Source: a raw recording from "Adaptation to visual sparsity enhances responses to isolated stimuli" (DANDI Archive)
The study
The authors image genetically targeted neurons of the motion-vision pathways in the optic lobe of living, head-fixed Drosophila while the fly views light and dark patterns. They ask how ON (brightening) and OFF (darkening) pathways adapt to stimulus sparsity, that is, whether contrast changes are rare and isolated or dense.

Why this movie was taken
It is one of many recordings across cell types and indicators, collected to compare visual responses to different stimulus statistics; nobody chose it for what it shows. Female, 2-7 days old, R19F01_iGluSnFR: Mi1 neurons (ON-pathway medulla cells) carry iGluSnFR, brighter when more glutamate reaches them. One two-photon plane, 930 nm excitation. Top: background-subtracted fluorescence. Bottom: difference from each pixel's clip median (grey none, white brighter, black dimmer), more heavily smoothed. First minute of 15 min; 156 frames, each averaging 5 raw frames, about 0.38 s apart at the stated 13 frames/s (the file also carries a conflicting rate of 3). Averaging blurs fast signals. Stimulus identity and times, and scale, are not recorded. Speckle is photon noise; paired black and white edges may be tissue motion; faint stripes may be stray stimulus light. Bleaching is uncorrected; orientation may be rotated or mirrored.

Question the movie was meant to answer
Does the glutamate signal at Mi1 neurons change during the recording, and if so where, when and in which direction?

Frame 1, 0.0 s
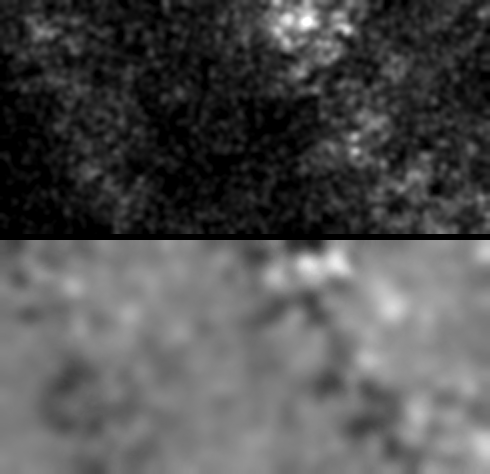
Mi1 neurons are columnar cells of the fly's medulla, one per visual column, and they carry brightening signals toward the T4 motion detectors. From other work, a major input is the lamina neuron L1, which releases glutamate in darkness and less of it in light; on Mi1 dendrites in layers M1 and M5 iGluSnFR therefore dims at light ON and brightens at light OFF [PMC6845231]. Inhibition through the chloride channel GluClα helps turn this into Mi1 excitation by light, but Mi1 keeps its ON responses when it alone loses GluClα, so other routes, including GABA, contribute [PMC6845231]. The sensor reports glutamate arriving at the membrane, not Mi1's own activity, and in the deeper output layers the same study found only weak rises to both ON and OFF. The experiment asks how such inputs adapt when contrast changes are rare or dense.

Here the sensor marks a patchy, brighter band of Mi1 processes and a fainter band across a nearly dark gap. These are probably arbors in different medulla layers, with the clumps perhaps being columns, but one plane cannot confirm this. The bright band already departs from its clip median, with lighter patches mostly along one flank and darker ones along the other. That pairing suggests the tissue is slightly displaced from its usual position, so I would not yet read it as glutamate rising and falling in neighbouring columns.

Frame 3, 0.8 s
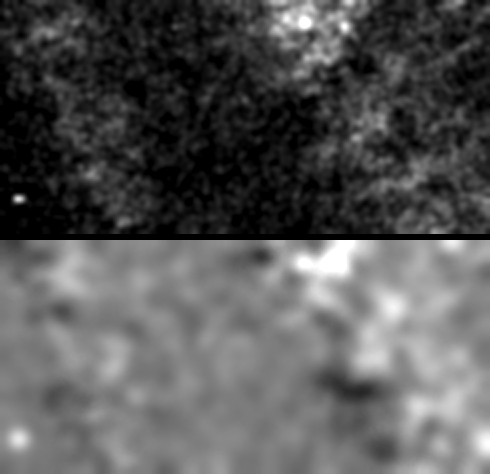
Mi1 processes in both bands gain signal within the first 0.4 to 0.8 s, so a shared rise in glutamate is possible alongside an obvious displacement of the tissue. The fainter band starts about a sixth below its median and reaches it by 0.8 s, the farther part of the bright band peaks at 0.4 s, and the brightest clump gains more than a tenth. Four other Mi1 recordings from this study also begin low and rise at once. L1 releasing more glutamate at a darkening would do this, but so could something about how every recording starts.

Along the brighter band, light patches persist on the flank away from the dark gap and dark ones on the flank facing it, in roughly the same places for 0.8 s. A steady offset of the arbors would do this, whereas opposite glutamate changes in adjacent columns would have to follow the band's edge by chance. Bleaching could also make early frames sit above the clip median, so a lasting excess is weak evidence for release.

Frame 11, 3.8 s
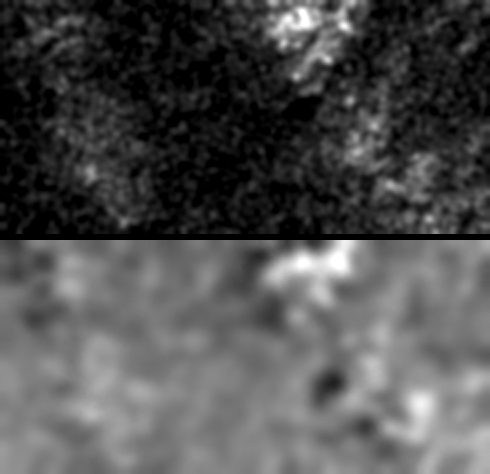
The Mi1 arbors slip further from their usual position or focus until about 1.9 s and then partly return, which explains most of the light and dark edges. By 3.8 s the light excess on the band's outer flank has weakened, the dark zone facing the gap has shrunk from a broad strip to a few compact spots, and the band's processes resolve into more distinct clumps. Changing L1 release would not be expected to redraw outlines in this way.

The brightest clump nevertheless stays mostly above its median, dipping near 1.5 s, and the lower part of the fainter band rises modestly from about 1.9 s, so a shared excess of glutamate in these seconds remains possible. Dark-adapted L1 terminals would hold release high like this, but tissue out of place would also give a lasting offset. One small patch on the outer flank is bright from 0.8 to 1.9 s and gone by 2.3 s; it fades as the tissue returns, so a process leaving the focal plane is at least as likely as local release.

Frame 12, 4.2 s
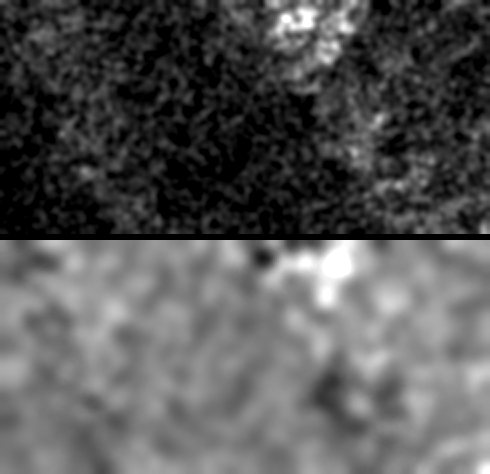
The fainter band loses signal at 4.2 s as the photon grain coarsens across the whole field, including the nearly dark gap, and this is the first change that looks like a response to light. Coarser grain after background subtraction means extra photons reaching the detector, probably from a bright stimulus. L1 would then release less glutamate, and the lower part of the fainter band drops from above its median to slightly below it between 3.8 and 4.2 s. A single noisy frame cannot establish the link, and the far part of the bright band dims only slightly.

The brightest clump does not follow. It stays well above its median and its excess gathers on the side away from the gap and in a lower lobe, while a compact dark spot deepens at its gap-facing edge. The thin oblique process seen in the clump at 3.8 s is replaced by rounder blobs, as if a slightly different slice of the arbors were in the plane. Displacement therefore still dominates there, and my suggestion that the tissue was settling back now looks premature.

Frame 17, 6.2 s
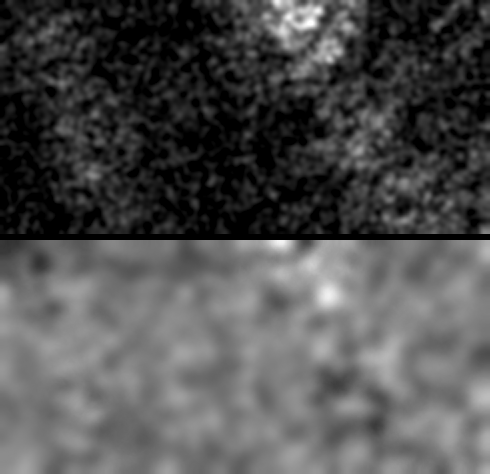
Glutamate reaching both Mi1 bands probably falls at 6.2 s, as the field's grain coarsens for a second time. At 5.8 s, with finer grain, both bands lie above their medians; one 0.4 s step later the fainter band and the far part of the bright band have each dropped below or close to them. L1 releasing less glutamate in light would produce this shared fall, and it repeats what the fainter band did at 4.2 s. It is too quick for bleaching. Part of the drop along one edge of the field is shared by the gap and so belongs to stray light.

The brightest clump follows a different course. Its excess, present for most of the time since 0.4 s, peaks at 5.0 to 5.4 s, weakens by 5.8 s and changes its internal pattern by 6.2 s, so much of it probably comes from a shift or focus change. Compared with its dark surroundings it hardly falls between 5.8 and 6.2 s. Dark spots stay on the gap-facing edge farther along the band, again suggesting displacement.

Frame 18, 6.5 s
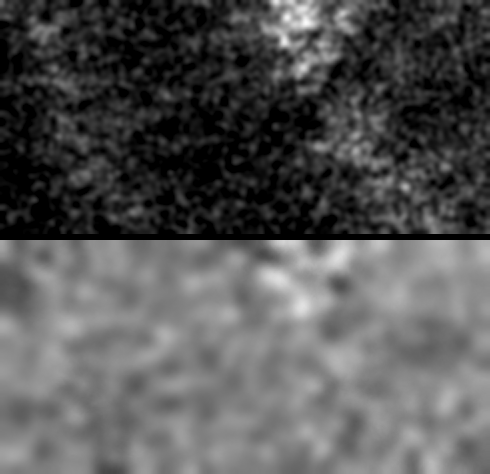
The Mi1 arbors shift toward the dark gap within one 0.4 s step, and this movement, rather than new glutamate, best explains the brightest clump. Its pairing reverses: the gap-facing edge, dark in one spot at 6.2 s, now carries two light patches, while the strongly light spot on the outer side gives way to a dark one. The clump's lower lobe also sits closer to the gap. L1 terminals could raise glutamate in some columns and lower it in their neighbours, but an exchange across the clump's width is more simply explained by movement.

Farther along the same band, the dark spots on the gap-facing edge largely fade, as the same shift would predict, and the fainter band moves slightly in the same direction. The grain stays coarse, so the probable light stimulus is still on. The fainter band also stays below its median, which the shift does not require and a continued reduction of L1 release would explain.

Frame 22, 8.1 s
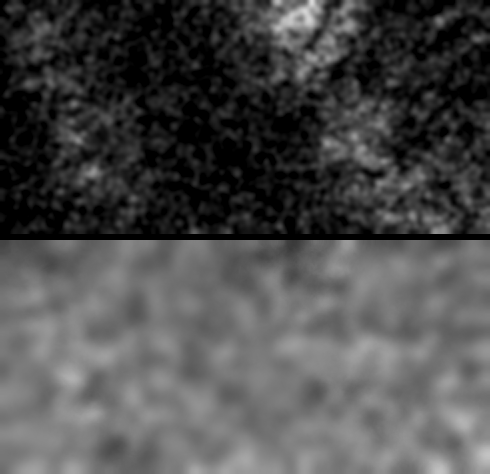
Both Mi1 bands brighten together at 7.3 s and dim again by 8.1 s, in step with the field's grain, so a shared glutamate response to light and dark is now the likeliest account. Grain is coarse to 6.9 s, fine at 7.3 and 7.7 s, and coarse again at 8.1 s. At the change to fine grain the fainter band gains about a fifth of its signal and the far part of the bright band nearly a tenth; both then decline, and the fainter band is below its median at 8.1 s. L1 releases more glutamate when light goes off and less when it returns. The cycle lasts about 2 s and began near 4 s.

The brightest clump joins the rise at 7.3 s but loses its excess by 7.7 s, one step before the grain coarsens. That ends a mostly raised level, on average about 14% above median, that had lasted since 0.4 s while the arbors matched their later outlines poorly. Return to the usual position or focus explains this loss better than reduced release.

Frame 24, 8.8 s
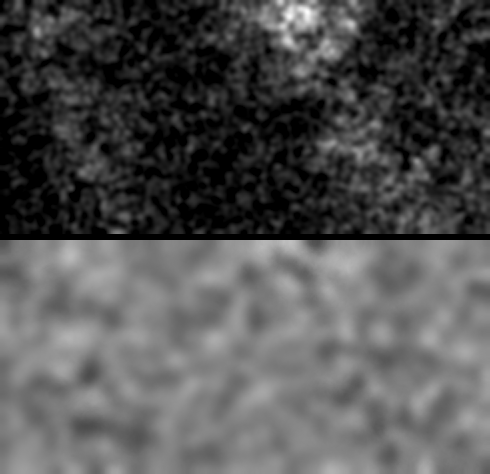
Glutamate input to the Mi1 bands probably stays reduced through 8.8 s, while coarse grain indicates that the bright stimulus is still on. Measured against the gap, both bands sink gradually from 8.1 to 8.8 s, and the far part of the bright band ends about 5% below its median. L1 holding its release down during light would do this. The changes are small beside the grain in any one frame, but their direction repeats the two earlier coarse periods.

The bands show no strong light and dark edges, so the arbors are close to their usual position. The brightest clump recovers from its slight deficit at 8.1 s and by 8.8 s holds small light patches around a thin dark streak, as a slight shift of its processes or photon noise could produce. The fainter band seems lighter along part of its length at 8.5 s, but the gap lightens as well, so this is mostly stray light rather than a pulse of release.

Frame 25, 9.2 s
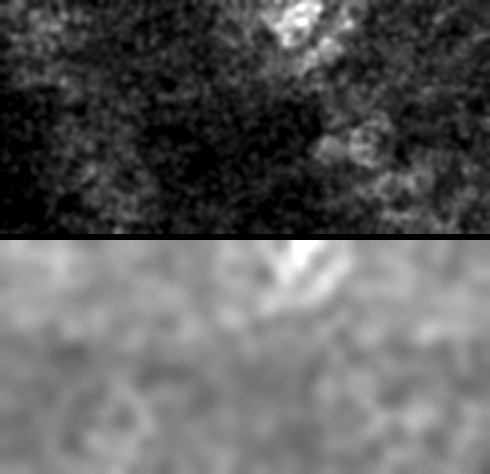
Glutamate reaching Mi1 processes probably rises at 9.2 s across both bands, as the grain turns fine and the bright stimulus seems to go off. The brightest clump gains about 10% within one 0.4 s step, the far part of the bright band gains more than a tenth, and the fainter band rises too. L1 terminals release more glutamate when light ends, so this shared rise has the expected direction and timing, and it repeats the rise at 7.3 s.

The clump's core and neighbouring lobe lighten as two oblique strips with only a small dark spot beside them, so sideways displacement fits poorly, and the arbors have not moved measurably. Its processes and the rounded profiles farther along the band look clearer largely because the grain is finer, not because focus has improved. The nearly dark gap at the clump's level also lightens, so some stray light adds to the increase there, but both bands rise above their dark surroundings.

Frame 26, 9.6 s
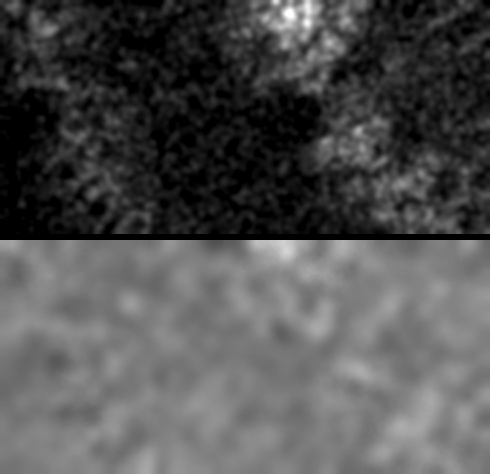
The glutamate rise in the Mi1 arbors decays within one 0.4 s step, although the grain remains fine and the stimulus therefore probably stays dark. The brightest clump loses about half its excess above the surrounding dark tissue, leaving a light remnant in the core and a weak patch near the lower lobe. The far part of the bright band falls only slightly, and the fainter band drops back toward its median. A transient burst of L1 release at light off, followed by a lower level, would decay in this way, and iGluSnFR can follow glutamate clearance this fast.

The arbors do not move measurably between the two frames, and no strong dark partner appears, so displacement is not a good explanation. Focus change remains possible for the clump, whose two strips break up. The fainter band and the gap settle together at the clump's level, so part of the earlier lightening there was stray light. The large clump excess lasted one frame.

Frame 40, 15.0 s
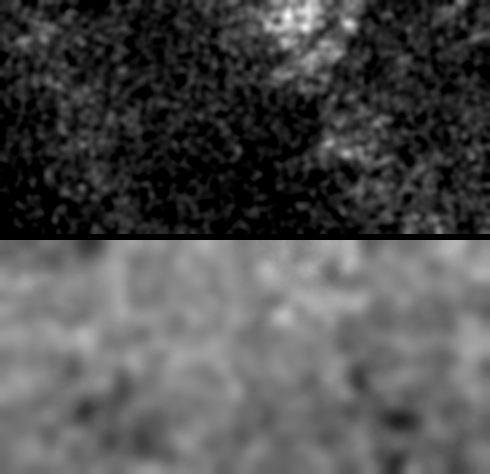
Glutamate input to both Mi1 bands keeps falling and recovering with the light, through a fourth and fifth cycle and into a sixth. Grain coarsens at 10.0 to 11.2, 12.3 to 13.1 and 14.2 to 15.0 s, and in each period the fainter band and the far part of the bright band dim; at 11.5 to 11.9 and 13.5 to 13.8 s grain is fine and both recover. The last fall is the deepest: the two bands are below median from 14.2 s, and by 15.0 s the far bright band is about a seventh down. L1 releasing less glutamate in light predicts this sign. Detector noise alone would not lower the mean, and the gap barely changes.

Movement is superimposed. At 11.5 s a light spot on the band's gap-facing edge sits beside a dark one while the arbors are slightly displaced. The brightest clump modulates less than the bands, with a small bright core at 13.1 s and a darker outer side at 14.2 s, perhaps because residual motion masks its response.

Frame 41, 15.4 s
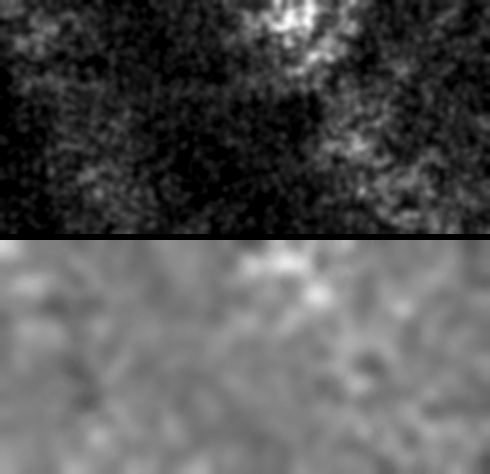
Glutamate reaching the Mi1 array rebounds at 15.4 s, as the grain turns fine and the bright stimulus seems to end for the sixth time. Within one 0.4 s step the compact dark spots farther along the bright band largely return to median and that part gains about a fifth of its usual signal. The fainter band recovers by more than a tenth, leaving one weaker patch, and the brightest clump gains two strong light patches, in its core and lower lobe. L1 releasing more glutamate at light off would raise all three together, as at 7.3 and 9.2 s.

Movement contributes to the detail: the lobe's extension toward the gap retracts and some profiles regain fuller outlines. It does not readily explain a net gain in both bands and the clump without equally strong dark partners. The dimming at 15.0 s was therefore brief because the light period was brief, which is a response rather than simply noise.

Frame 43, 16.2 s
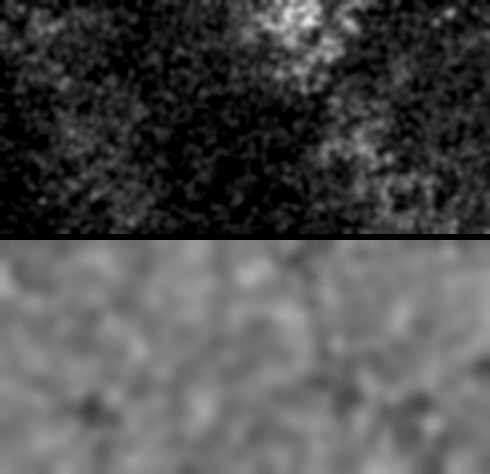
Glutamate reaching the Mi1 array falls again by 16.2 s as the field's grain coarsens, the seventh such period. The brightest clump loses its excess over two steps: its core and lower lobe weaken at 15.8 s, then drop to or just below median with a small dark patch in the core. The far part of the bright band, still raised at 15.8 s along a compact spot and trailing streak, loses more than a tenth of its signal by 16.2 s and dark spots appear in it. The upper part of the fainter band is already lower at 15.8 s. L1 reducing its release after brightening predicts the direction, and the stagger may simply reflect where light fell during frame averaging.

The band's profiles are also redrawn, opening around dark hollows, so a slight change of position adds to the pattern, and individual dark spots are unreliable in coarse grain. One small dark spot in the fainter band persists across all three frames, though a displaced process could cause it.

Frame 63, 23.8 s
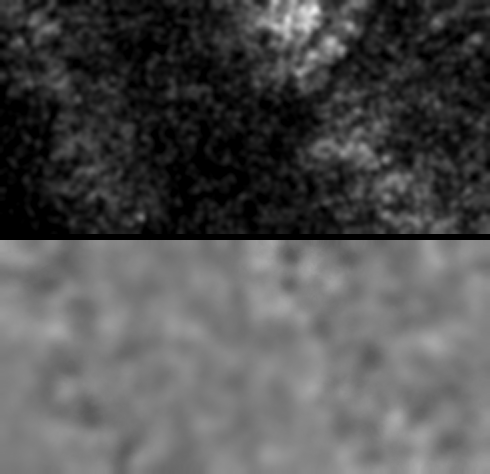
The rhythmic glutamate changes stop after 17.3 s, when the coarse grain ends and the probable flashes cease. At 16.5 and 16.9 s both Mi1 bands are below median; at 17.3 s the brightest clump rebounds in its core and neighbouring lobe, and the fainter band recovers from its deficit. This is the last light-off rebound, with L1 release rising again, and the clump's excess is nearly gone by 18.8 s. Thereafter grain stays fine and the bands fluctuate without a shared rhythm. That both end together supports light as the driver.

From 20.0 s the clump more often holds dark spots, strongest in its core at 20.4 s, with lighter patches beside them. By 23.8 s small light and dark spots are mixed within it. That pairing suggests displaced processes more than reduced glutamate, though slow drift or bleaching could also lower the baseline. The fainter band's dark spot recurs at 20.0 and 23.8 s but not throughout, so shifting tissue suits it better than a steady loss of input.

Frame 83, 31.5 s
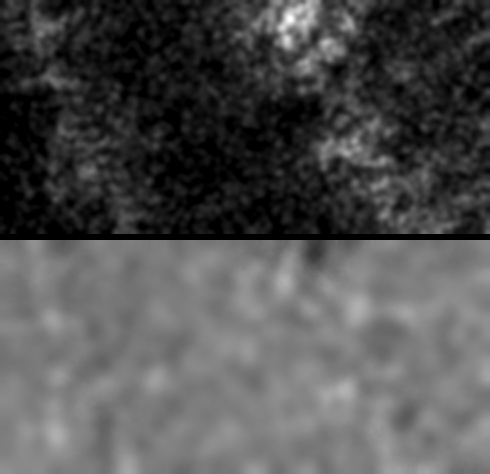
Glutamate input to the Mi1 array shows no sustained change; brief opposite changes and shifting arbors fill this interval. From 25.0 to 28.5 s the brightest clump is often slightly below median, with dark patches that come and go rather than grow steadily; at 26.5 s a lighter flank lies toward the gap, as displacement that way would produce. At 28.8 s the fainter band narrows to a thin oblique process and, farther along the bright band, light spots sit beside a dark one. Glutamate alone would not redraw outlines this way.

The largest swing comes next. The clump's core is about 10% below median at 29.6 s and about 10% above it at 30.4 s, when the far part of the bright band is nearly a tenth down; at 30.8 s that part swings above median as the clump's excess fades. Columns seeing opposite contrasts could receive opposite L1 input, but a tilt or focus change could also do this. By 31.5 s the clump again pairs a light gap-facing strip with a dark outer spot.

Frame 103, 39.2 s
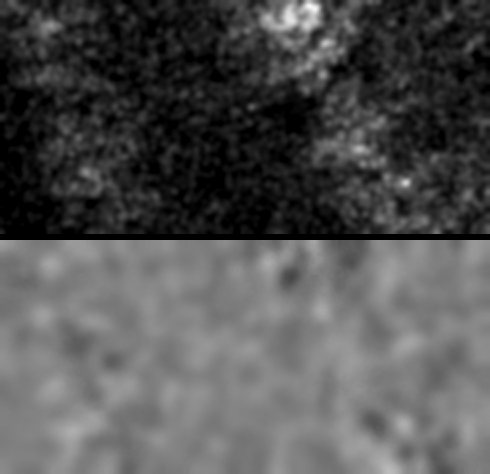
Glutamate input to the Mi1 array shows no lasting change, but 36.5 s brings a broad, one-frame deficit in the bright band. Its middle stretch and outer flank dim together across several clumps, by about 16%, while the brightest clump's core, well below median at 35.8 s, becomes strongly light. One step later, at 36.9 s, both reverse: the band is above median and the core below. The pattern resembles the opposition at 30.4 and 30.8 s. L1 terminals could do this if brightening reached some columns and darkening others.

The middle processes also look smaller and more broken at 36.5 s. The arbors show little sideways displacement, but a tilt bringing the clump into focus and the rest out would produce the same opposition, and a repeated body movement could repeat it. The reversal within 0.4 s rules out bleaching but suits either cause.

At 39.2 s the clump holds a dark core spot beside lighter patches, and farther along a compact bright spot adjoins dark ones, again suggesting displacement or noise. The fainter band shows only weak, shifting patches, so nothing here supports an array-wide response.

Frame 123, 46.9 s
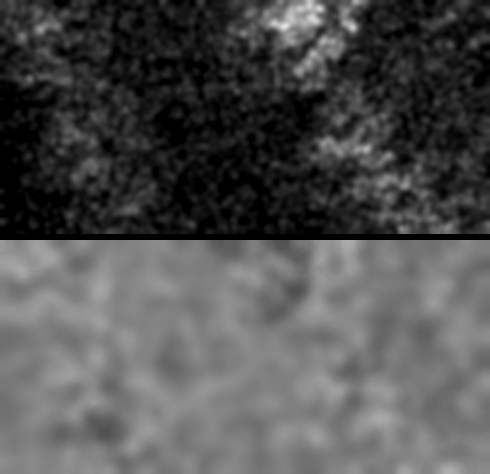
Glutamate input to the Mi1 array still shows no lasting or shared change; the brightest clump instead behaves like an arbor rocking toward and away from the gap. Its gap-facing side is strongly light at 43.1 s with a weaker dark arc on the lower and outer side, dark at 44.2 s, light again at 45.8 s with a dark outer spot, and dark into the core at 46.9 s, when the outer flank lightens. Back-and-forth displacement predicts these reversals. Alternating L1 release onto neighbouring columns could produce them too, but the clump's outlines also change: by 46.9 s a dark cleft separates its core from the outer processes.

The fainter band holds a light spot at 43.1 s and a dark patch in nearly the same place at 46.9 s. Glutamate arriving and then falling below baseline is possible, but paired light and dark spots at 45.8 s favour movement there too. The broad mid-band deficit of 36.5 s does not return; dark spots there at 44.2 s are smaller, and light patches occupy parts of the band by 46.9 s.

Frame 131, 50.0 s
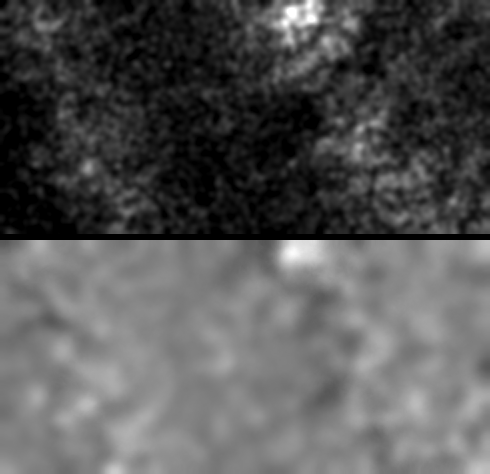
The bright Mi1 band repeats its opposite change at 48.5 s, with its middle and outer flank dimming by about 14% while the brightest clump's core lightens by about 12%. At 48.8 s the pattern reverses: the flank is above median, the core is back at it, and a patch of the fainter band lightens. This closely repeats the event at 36.5 s. A visual contrast that darkens some columns while brightening others could drive L1 input this way, but a stereotyped tilt of the brain would do so too, and the arbors show little sideways shift.

A spot in the fainter band sits above its median, with varying strength, from 47.3 to 50.0 s, close to where a dark patch lay at 46.9 s, and by 50.0 s weak light patches extend along that band. This band has risen slowly by roughly 15% since about 20 s while drifting in position, so tissue moving through the plane explains the lasting excess better than glutamate.

At 50.0 s the clump's core lightens strongly while its lower lobe dims. Because the imaged area cuts through this clump, movement could bring in bright processes from outside.

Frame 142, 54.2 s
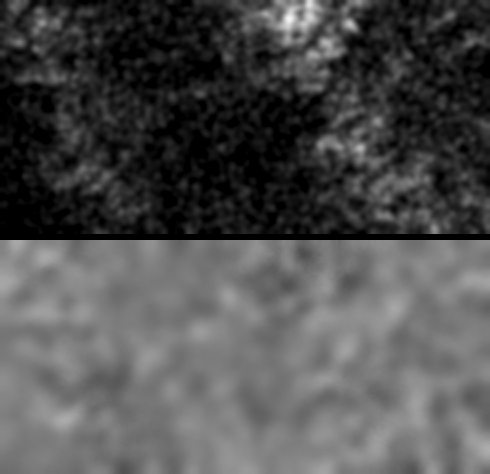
The brightest Mi1 clump loses its excess abruptly and then flickers, without settling whether glutamate input fell or the arbors moved. Its core is strongly light from 50.0 s and is joined by an outer lobe at 50.8 s. One step later, at 51.2 s, the core averages below its median, with a dark streak along the gap-facing edge and the outer lobe still light, as a shift away from the gap would produce. The core recovers at 52.3 and again at 53.1 s before dark patches replace the excess from 53.5 s. L1 releasing less glutamate after brightening could produce one fall, but two rebounds argue against a steady decline.

The fainter band's weak light spots also fluctuate, then strengthen at 53.5 s as its processes sharpen into a rounded outline. By 54.2 s it pairs a dark patch nearer the gap with a light spot on its far side, while faint light spots lie on the clump's gap-facing side. Individual spots are close to the noise, and no array-wide change emerges.

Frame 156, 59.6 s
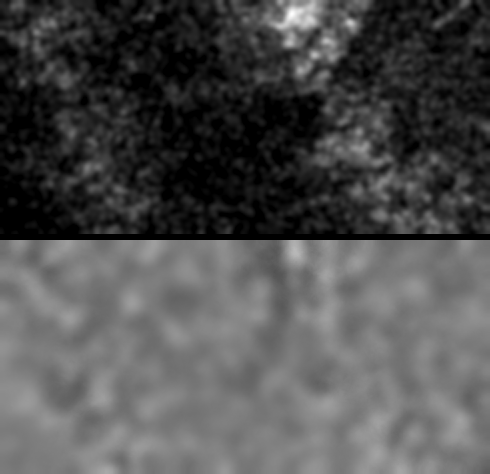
Glutamate input to the Mi1 array ends this minute without a sustained change, after one more brief excess in the brightest clump. The clump's core lightens by about 13% at 54.6 and 55.0 s and is back at median by 55.4 s. At 55.0 s a patch of the fainter band lightens with it, as extra L1 release onto both might produce, but processes farther along the bright band dim in spots. That mixture resembles the patterns at 36.5 and 48.5 s, which suggests a recurring cause; neither a repeated local contrast nor a repeated tilt can be excluded. The coarse-grain cycles of the first 17 s do not return.

At 56.2 s the clump's core holds a dark spot, and at 56.9 s dark spots line much of the bright band's gap-facing edge, suggesting a shift away from the gap. The fainter band is mostly above its median until its last frames, in keeping with its slow positional drift. By 59.6 s both bands lie near their medians with weak light and dark pairs. Brief glutamate responses cannot be excluded.

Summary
Mi1 neurons relay brightening toward T4 motion detectors. From other work, L1 releases glutamate in darkness and less in light, so iGluSnFR on Mi1 dendrites in layers M1 and M5 dims at light ON and brightens at light OFF [PMC6845231].

Here two bands of Mi1 processes, probably different medulla layers, kept their general arrangement for the minute. Until about 7.3 s the arbors were displaced or out of focus, and the brightest clump averaged about 14% above its median. From about 4 to 17 s the photon grain coarsened seven times, about every 2 s, probably because a bright stimulus added stray light. Both bands dimmed in nearly every coarse period and rebounded when it ended. After 17.3 s this rhythm stopped. Later changes were brief and mixed: at 36.5 and 48.5 s, more weakly at 30.4 and 55.0 s, the clump's core lightened while the rest of its band dimmed. From 43.1 to 46.9 s the clump's light and dark sides reversed repeatedly, suggesting rocking tissue.

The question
Yes, most probably. Between about 4 and 17 s the glutamate signal falls in light and rises in dark across both bands. After the first period, the fainter band and the far part of the bright band were about 15% dimmer in coarse-grain than in fine-grain frames, the brightest clump about 5%. The nearly dark gap hardly changed in absolute terms, and the link in the bands survives allowing for measured motion. Four other Mi1 recordings show the same cycles at almost the same times, and an L3 calcium recording is low in coarse grain and high in fine grain, as an OFF-responding lamina neuron should be. The sign fits L1 input, although the movie does not identify the source. The rebounds at 7.3, 9.2 and 15.4 s are the clearest rises; the fall by 15.0 s is the deepest. The first cycle is masked in the bright band by displacement. Stimulus timing is inferred from grain, since no record was kept. After 17.3 s I cannot attribute any change to glutamate; the fainter band's slow rise follows its drift in position.

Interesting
1. At 9.2 s the signal jumps and has partly decayed by 9.6 s although darkness seems to continue. L1 release may be transient at light off. Confidence is moderate, because frame averaging is coarse. Unaveraged traces aligned to recorded flashes would give the time course, and silencing L1 would test the source.

2. Both bands dim in light. Other work found this in M1 and M5, whereas M9/10 rose weakly to both ON and OFF [PMC6845231], so these bands may be the two dendritic layers. Confidence is low without a depth reference; volume imaging would decide.

3. At 36.5 and 48.5 s the clump's core lightens while the rest of its band dims, then the pattern reverses one frame later. Columns may have seen opposite contrasts, or the brain may have tilted in the same way twice. Confidence in release is low. Mapping each column's receptive field, with a glutamate-insensitive membrane marker for motion, would separate these.

